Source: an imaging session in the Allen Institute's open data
# When an hour of 40 Hz flicker ends, visual cortex stays changed for at least six minutes

In this mouse, the upper layers of primary visual cortex reacted more strongly to the end of an hour of flickering light than to its beginning. When the light came on, about one neuron in twenty was clearly excited, and most of that response faded within minutes. When it went off, about one neuron in eleven was excited, in a group that switched on within a fraction of a second. These were largely different cells, and as a group they were still above their original level when the recording ended six and a half minutes later. Around them the network became unusually quiet, and the way individual neurons followed the animal's running was rearranged. Almost none of this shows in the average activity of the population.

## The circuit and the experiment

Layer 2/3 of primary visual cortex receives the visual signal from layer 4 and the thalamus, mixes it with information about movement and arousal, and passes it to other cortical areas. Its excitatory cells fire sparsely and are held in check by local inhibitory neurons.

An hour of 40 Hz light has been proposed as a treatment for Alzheimer's disease, although the reported reduction of amyloid in mice has not always been reproduced (eNeuro 2023, PMC10408781). Electrical recordings show that the rhythm weakens at each step from the thalamus to the superficial cortex, and that it mainly entrains fast-spiking inhibitory cells (Cell Reports, PMC7617239). The question here is what the hour does to each neuron's level of activity. Calcium imaging is too slow to say whether spikes followed individual flashes.

The animal was an eight-month-old female with no Alzheimer's mutation, head-fixed on a running disc, with no task or reward. Excitatory and inhibitory neurons alike carried the calcium indicator jGCaMP8s, concentrated in their cell bodies, and could not be told apart. The results describe 2,125 neurons at seven depths from 80 to 300 µm, in a column 400 µm wide, each sampled 9.5 times a second. The mouse was an exceptional runner. She was moving 96% of the time and covered about 1.8 km, so this is a cortex in almost continuous locomotion.

The flicker was not logged, but a little of its light reached the microscope and dated it precisely. It was a 40 Hz square wave, on for half of each cycle, that began ten minutes into the recording and lasted 60 minutes. The stimulus record lists films instead, but the cortex showed no sign of seeing them. Across 20 repeats of one film, all played during the flicker, the average neuron's correlation from repeat to repeat was below 0.001. Changes of film before and after the flicker evoked no burst of activity either. The screen was probably blocked or out of view, but what the mouse could see without the flicker is unknown.

Percentages below describe a cell's fluorescence above that of its immediate surroundings, which cancels the stray light. They are not firing rates. "Baseline" means the ten minutes before the flicker.

## 1. Flicker excited and suppressed two small, equal groups

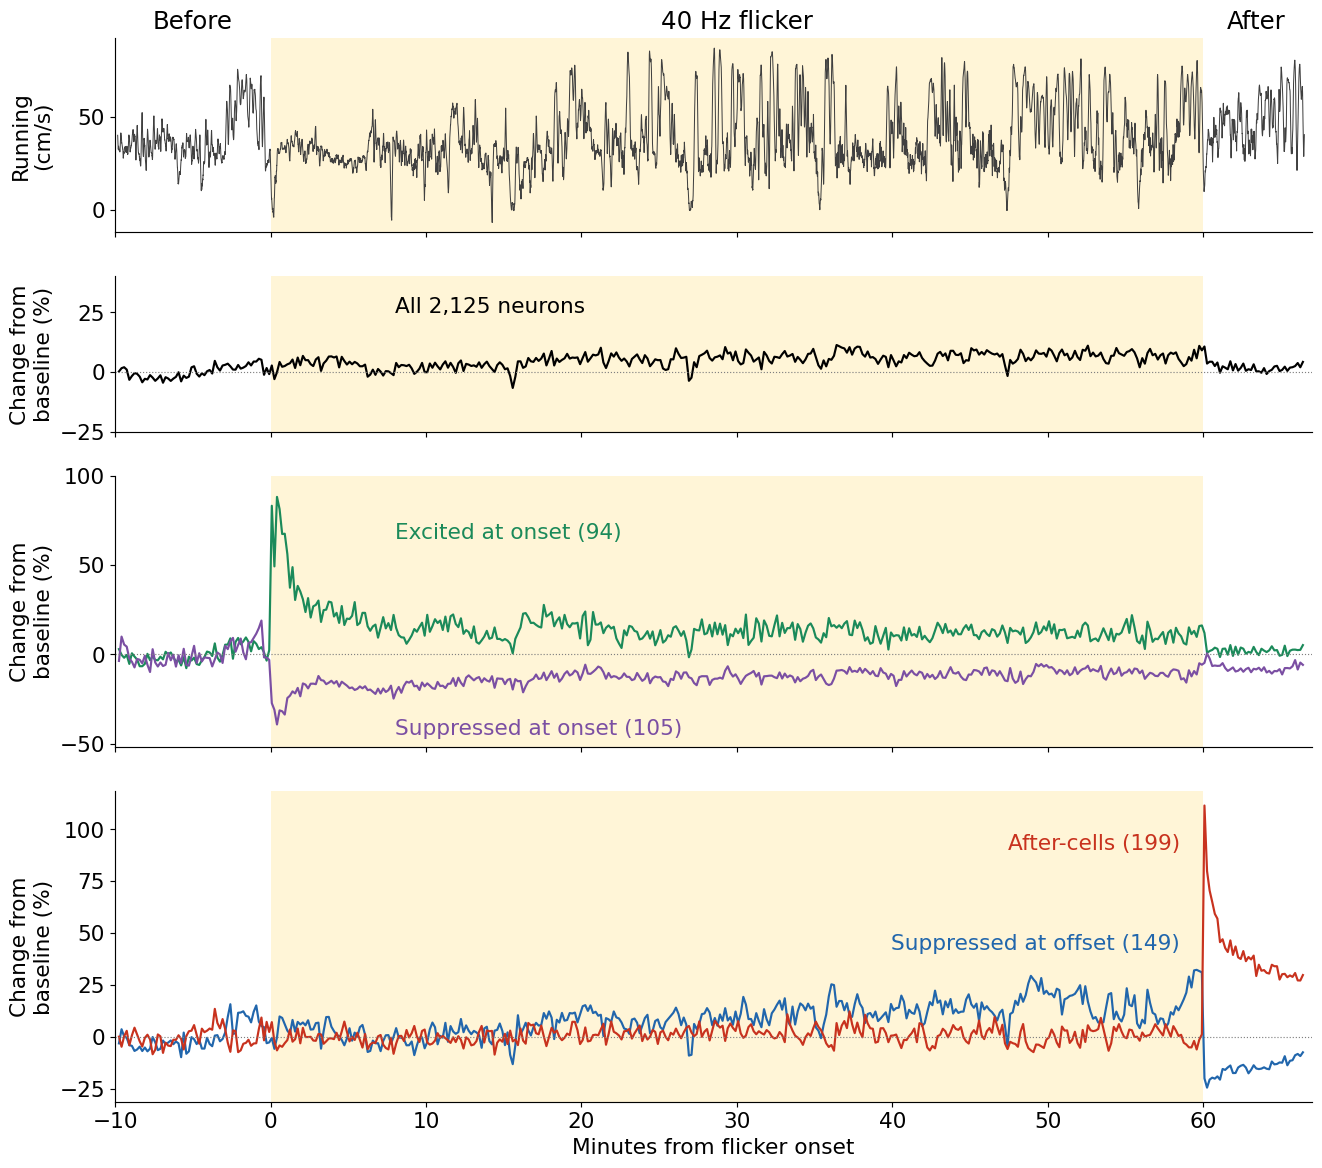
In the first minute of flicker, 4.4% of neurons were excited and 4.9% were suppressed, meaning that they changed by more than three times their usual minute-to-minute variation during the flicker. At arbitrary moments during the hour, about 0.2% of cells met either criterion, and never more than 2.2%. The two groups largely cancelled, leaving the population 1% above baseline.

The excited cells adapted quickly. They stood 73% above baseline in the first minute, 41% in the second, about 15% between five and ten minutes, and 12% at the end of the hour. That remainder largely disappeared when the light went off. The suppressed cells fell by 32% and recovered to 10% below baseline. The whole population crept up to 7% above baseline by the end, but it had already been rising before the light came on, so this cannot all be credited to the flicker.

The mouse clearly noticed the light. She had averaged 41 cm/s in the preceding minute, and within seconds she halted and stepped backwards. After about 25 seconds she was running again, and her average over the hour, 38 cm/s, matched her baseline of 39. The halt does not explain the cells' responses, because 4.4% were still excited and 3.7% suppressed once she had resumed.

A likely explanation is that most layer 2/3 excitatory cells smooth out so fast a rhythm and treat it as a step in brightness. The retina would adapt to that step, while local inhibition would offset what excitation gets through.

## 2. The end of the flicker switched on a long-lasting group

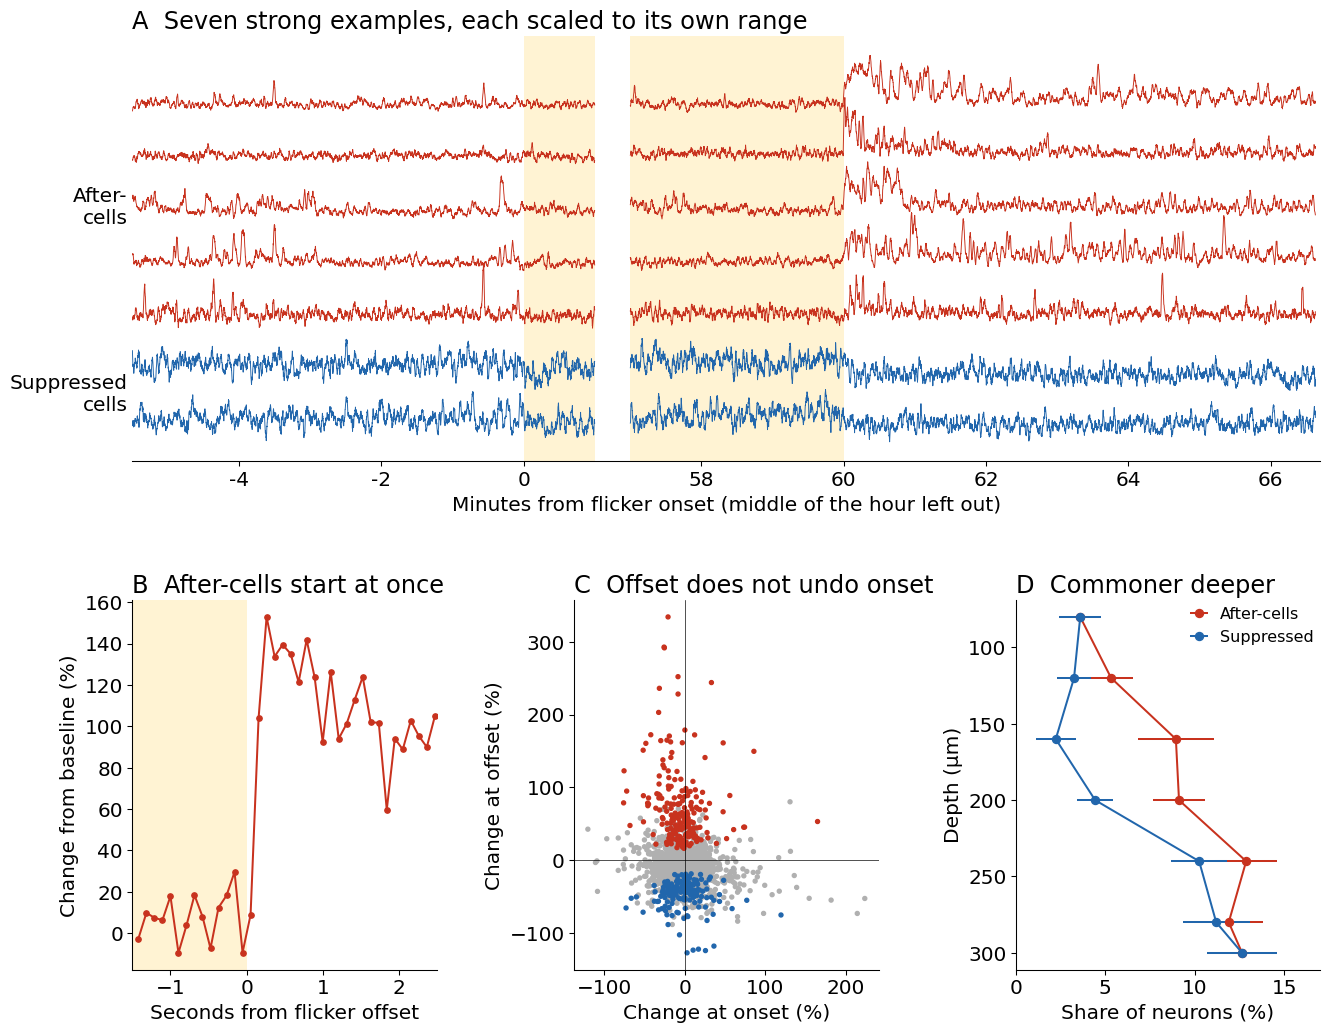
When the light went off, 199 neurons, 9.4% of the population, were excited by the same criterion. I call them after-cells. They were twice as numerous as the cells excited at onset, although the criterion favours cells that were quiet during the flicker. Judged against each cell's variation at baseline, the gap narrowed to 10% against 8%. Large rises, of more than 50%, were nonetheless nearly twice as common at the offset. For 81% of after-cells, the first minute after the flicker was more active than any of the 69 minutes before it.

They started abruptly, reaching half of their peak in about 0.15 seconds (panel B). They averaged 111% above baseline over the first ten seconds and 74% over the first minute. The decline had a fast part, with a time constant of about 24 seconds, and a slow part that outlasted the recording. In the final minute, which played no part in picking them out, they were still about 29% above baseline. At that point 82% of them exceeded their own baseline, compared with 50% of other neurons. Some gave repeated large transients for minutes, while others subsided much sooner (panel A).

The after-state kept its shape as it faded. Across all neurons, the pattern of rises and falls in the last minute correlated at 0.70 with that in the first.

The mouse slowed around the offset, from 57 cm/s in the minute before to 33 in the minute after, but running does not account for the after-state. From two minutes after the offset onward, after-cells were 30–35% above baseline at every range of speed from 20 to over 65 cm/s. At the same speeds late in the flicker they were within 3% of baseline. Stray light does not account for it either, since the effect was the same when only the dark half of each flicker cycle was used. It remained, somewhat smaller, with no correction for surrounding tissue, and the focus drifted by no more than 1.5 µm over the session.

So fast a start points to an ordinary visual response to the light going off. The long tail needs something slower. The retina is the simplest candidate, because its recovery from bright light takes many minutes. In humans, rod current needs about half an hour after a strong bleach (Journal of Physiology 2022, PMC9796346), though the brightness of this flicker is unknown. My guess is that the after-cells carry something like an afterimage, a lasting imbalance between the pathways for light and dark. This session does not show that the effect arises in the cortex.

## 3. The offset was not the onset in reverse

If the flicker had simply held some cells down and then released them, the after-cells would be the cells suppressed at onset. They were not. Only 13 of the 199 had been suppressed at onset, where chance predicts 10. Seven had been excited, where chance predicts nine. Across the population, the change at onset barely predicted the change at offset, with a correlation of −0.14 (panel C). Averaged over the hour of flicker, after-cells sat within 1% of baseline. Calcium reveals little about inhibition of a cell that is already nearly silent, however, so a hidden suppression followed by a rebound remains possible. There is a hint of one. In the cells with the largest rises at offset, the variance of second-to-second fluctuations had fallen by 22% during the flicker, against 5% in other neurons.

The separation applies to responses lasting a minute, and less to the first moments. A third of the cells excited in the first two seconds of flicker were also excited in the first two seconds after it, about four times the chance overlap. Nor were after-cells reserved for the end of the light. About half a minute before the flicker began, a brief burst of unknown cause lifted them by 48% and other neurons by only 10%.

Otherwise there was little sign that the after-cells formed a tight assembly beforehand. Their mean pairwise correlation at baseline was 0.011, against 0.007 in comparable cells, although noise shrinks both values. They lay across the whole field, intermingled with other neurons and only weakly clustered. They may simply be cells that receive a similar visual input.

## 4. Other neurons fell quiet, especially deeper ones

At the offset, 149 neurons, or 7.0%, were suppressed. This group had climbed gradually during the hour, to 16% above baseline in its last ten minutes. Within about two seconds of the offset they dropped. They averaged 21% below baseline in the first minute and were still about 8% below in the last. The drop held at matched running speeds.

The quieting went beyond this group. Among all neurons other than the after-cells, second-to-second fluctuations unrelated to running shrank to about half the variance they had late in the flicker. That was lower than in any of the 14 earlier five-minute periods, including those before the light came on. In the after-cells the same measure rose about threefold, and their share of all such fluctuation grew from under a tenth to about a third. Ongoing activity had shifted towards a small part of the network, while the population mean ended only 3% above baseline.

Both sides of this change grew with depth (panel D). After-cells made up 4.6% of neurons at 80–120 µm and 12.5% at 240–300 µm. Suppressed cells rose from 3.4% to 11.2%. The after-cell gradient held among cells of similar signal quality. Excitation at onset leaned the other way, at 6.5% of shallow cells and 3.4% of deep ones, but that gap narrowed once running was taken into account.

Visual responsiveness in general is known to increase from layer 2 towards layer 4 (eNeuro 2020, PMC7092962). This could explain the gradient at offset, though not its absence at onset. The quieting could come from inhibition recruited by the after-cells. It could equally reflect a light-adapted eye that no longer registers dim surroundings.

## 5. Brief pauses excited the circuit, but standing still quieted it

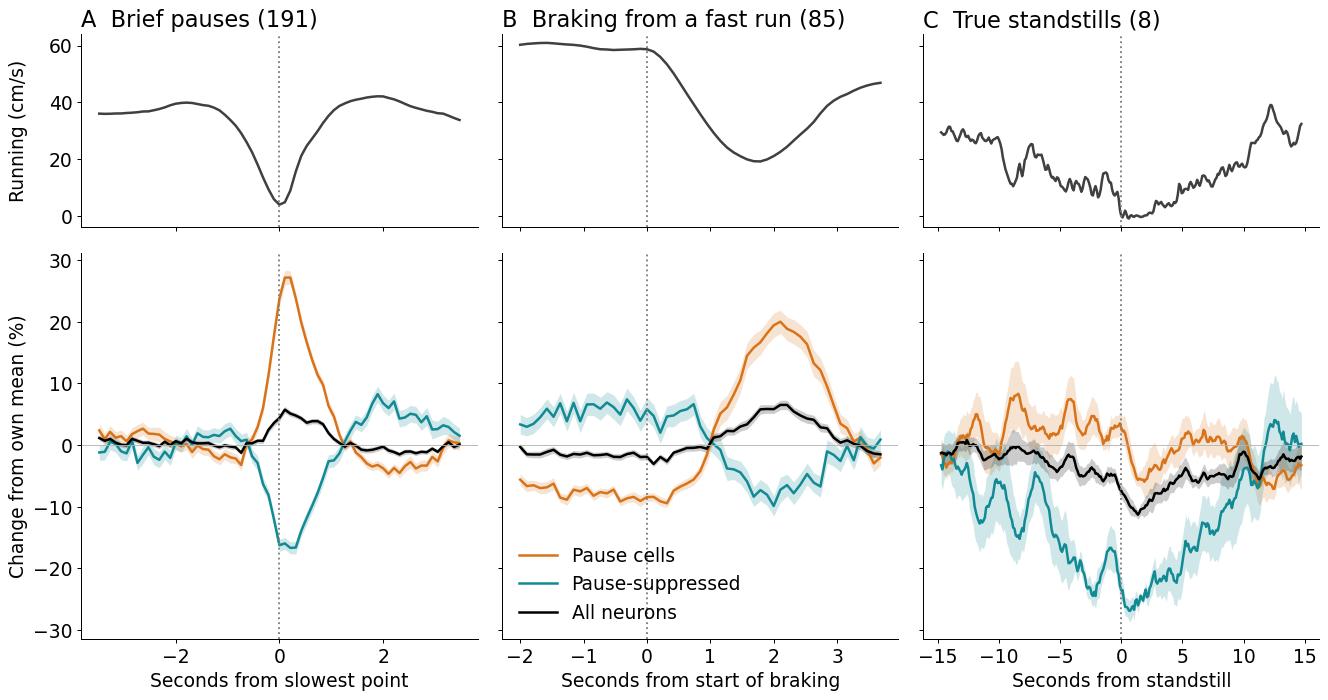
The mouse often broke her run with a pause of about 1.4 seconds, slowing by at least 25 cm/s and then speeding up again. She did so 383 times during the flicker. These pauses engaged more neurons than either edge of the light, although hundreds of repeats also make weak responses easier to detect. In all, 26% of neurons were excited and 8.5% were suppressed, against 0.3% changing by chance.

Cells picked out on half of the pauses rose by an average of 21% on the other half, peaking about 0.1 seconds after the slowest point (panel A of this figure). The suppressed cells fell by 14%. Pause cells were commonest at 200 µm, where they made up 40% of neurons, although that depth also gave the clearest signal. Pause-suppressed cells lay deeper, forming 13–14% of neurons at 240–300 µm and less than half that share above.

Pause cells did not simply prefer low speed. The mouse came to a true standstill only eight times after the first minute of flicker, for 40 seconds in total. Each time the population dimmed, by about 9% on average (panel C). The pause cells themselves fell by 5% and the pause-suppressed cells by 24%. The fall was 15% at the two deepest levels and 7% at the two shallowest. Bright but inactive cells changed by 2% in pauses and 4% at standstill. Movement of the brain or changes in blood flow could therefore supply up to half of the population-wide changes, but little of the two groups' responses to pauses.

Two influences seem to be at work. One is the well-known lift that locomotion gives to visual cortex, which is lost when the animal really stops. The other is a burst tied to the interruption of a run. The population burst was 3–5% before, during and after the flicker, so it does not need the flickering light. A shift of gaze is a plausible trigger, because eye movements send this area a strong non-visual signal through the pulvinar (Nature 2022, PMC9534749). No eye measurements were available to test this. Part of the response may also be visual. The flicker light reaching the microscope grew by a quarter during pauses, which suggests a change in her posture or eyes that could also have altered what she saw.

## 6. The cortex followed braking but gave no clear warning of it

On 85 occasions during the flicker, the mouse braked out of a steady, fast run (panel B). In the two seconds beforehand, population activity could not distinguish these moments from equally fast running that continued. On a scale where 0.5 is chance and 1 is perfect, it scored 0.52–0.58, within the range of shuffled data. About a second after braking began, the score had risen to about 0.8.

Pause cells reached half of their rise only 1.3 seconds into the slowdown. They therefore seem to report a manoeuvre already under way, as expected of sensory feedback or a relayed movement signal. They do become active before the mouse speeds up again. Braking and restarting came so close together, however, that this is not evidence that they prepare the restart.

## 7. Speed preferences held through most of the flicker and changed when it ended

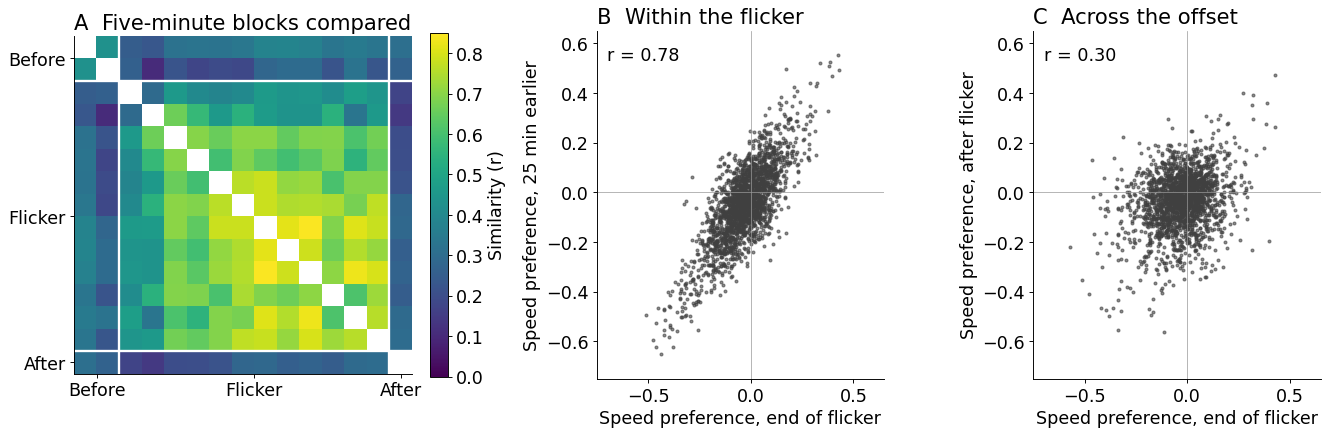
A neuron's speed preference here is how strongly its activity rose or fell with running speed. For most of the flicker these preferences were stable. Across cells, the first and second half-hours correlated at 0.89. Single five-minute blocks in the second half-hour agreed at 0.75 on average, and the last block agreed just as well with one 25 minutes earlier (panel B). The exception was the first ten minutes, when cells were still adapting and the mouse varied her speed little. Those blocks matched the late ones at only about 0.4 (panel A).

After the offset, agreement with the late blocks fell to 0.28 (panels A and C). The new preferences were not noise, because their own reliability was 0.71. Nor was the change confined to the cells that responded to the offset, since without them the agreement was 0.24. A readout of speed learned in the first half-hour of flicker tracked the mouse at a correlation of 0.84 in the second half-hour, but only 0.49 afterwards. The mouse was still running with frequent pauses, and pauses still excited the population as much as before, but the cast of cells had largely changed.

Preferences before the flicker also matched the flicker poorly, at 0.32. The change at the offset may therefore reflect whether the light is on, and need not be an after-effect of the hour. The baseline preferences were measured less reliably, so it is unclear whether they returned.

Other work shows that the effect of running depends on visual context. In darkness, excitatory and somatostatin cells largely lose their running responses, while most VIP and parvalbumin interneurons keep theirs (Pakan and colleagues, eLife 2016, PMC5030095). A plausible mechanism here is that movement acts on whichever cells the current visual input has brought near threshold. When that input changes, different cells would express the movement signal.

## What this session does and does not show

In this one running mouse, an hour of flicker left the mean activity of upper visual cortex nearly unchanged, yet its end changed which neurons were active for at least six minutes. The change was still fading when the recording stopped, so how long it lasts is unknown.

The light came on once and went off once, and there was no comparison with steady light. Nothing here shows that the after-state requires 40 Hz, or a full hour, or any synaptic change in the cortex. Pupil size and room lighting were not available, so a lasting change in arousal or illumination may also contribute. If the retinal explanation is right, an hour of steady light of the same average brightness should leave much the same after-cells behind.

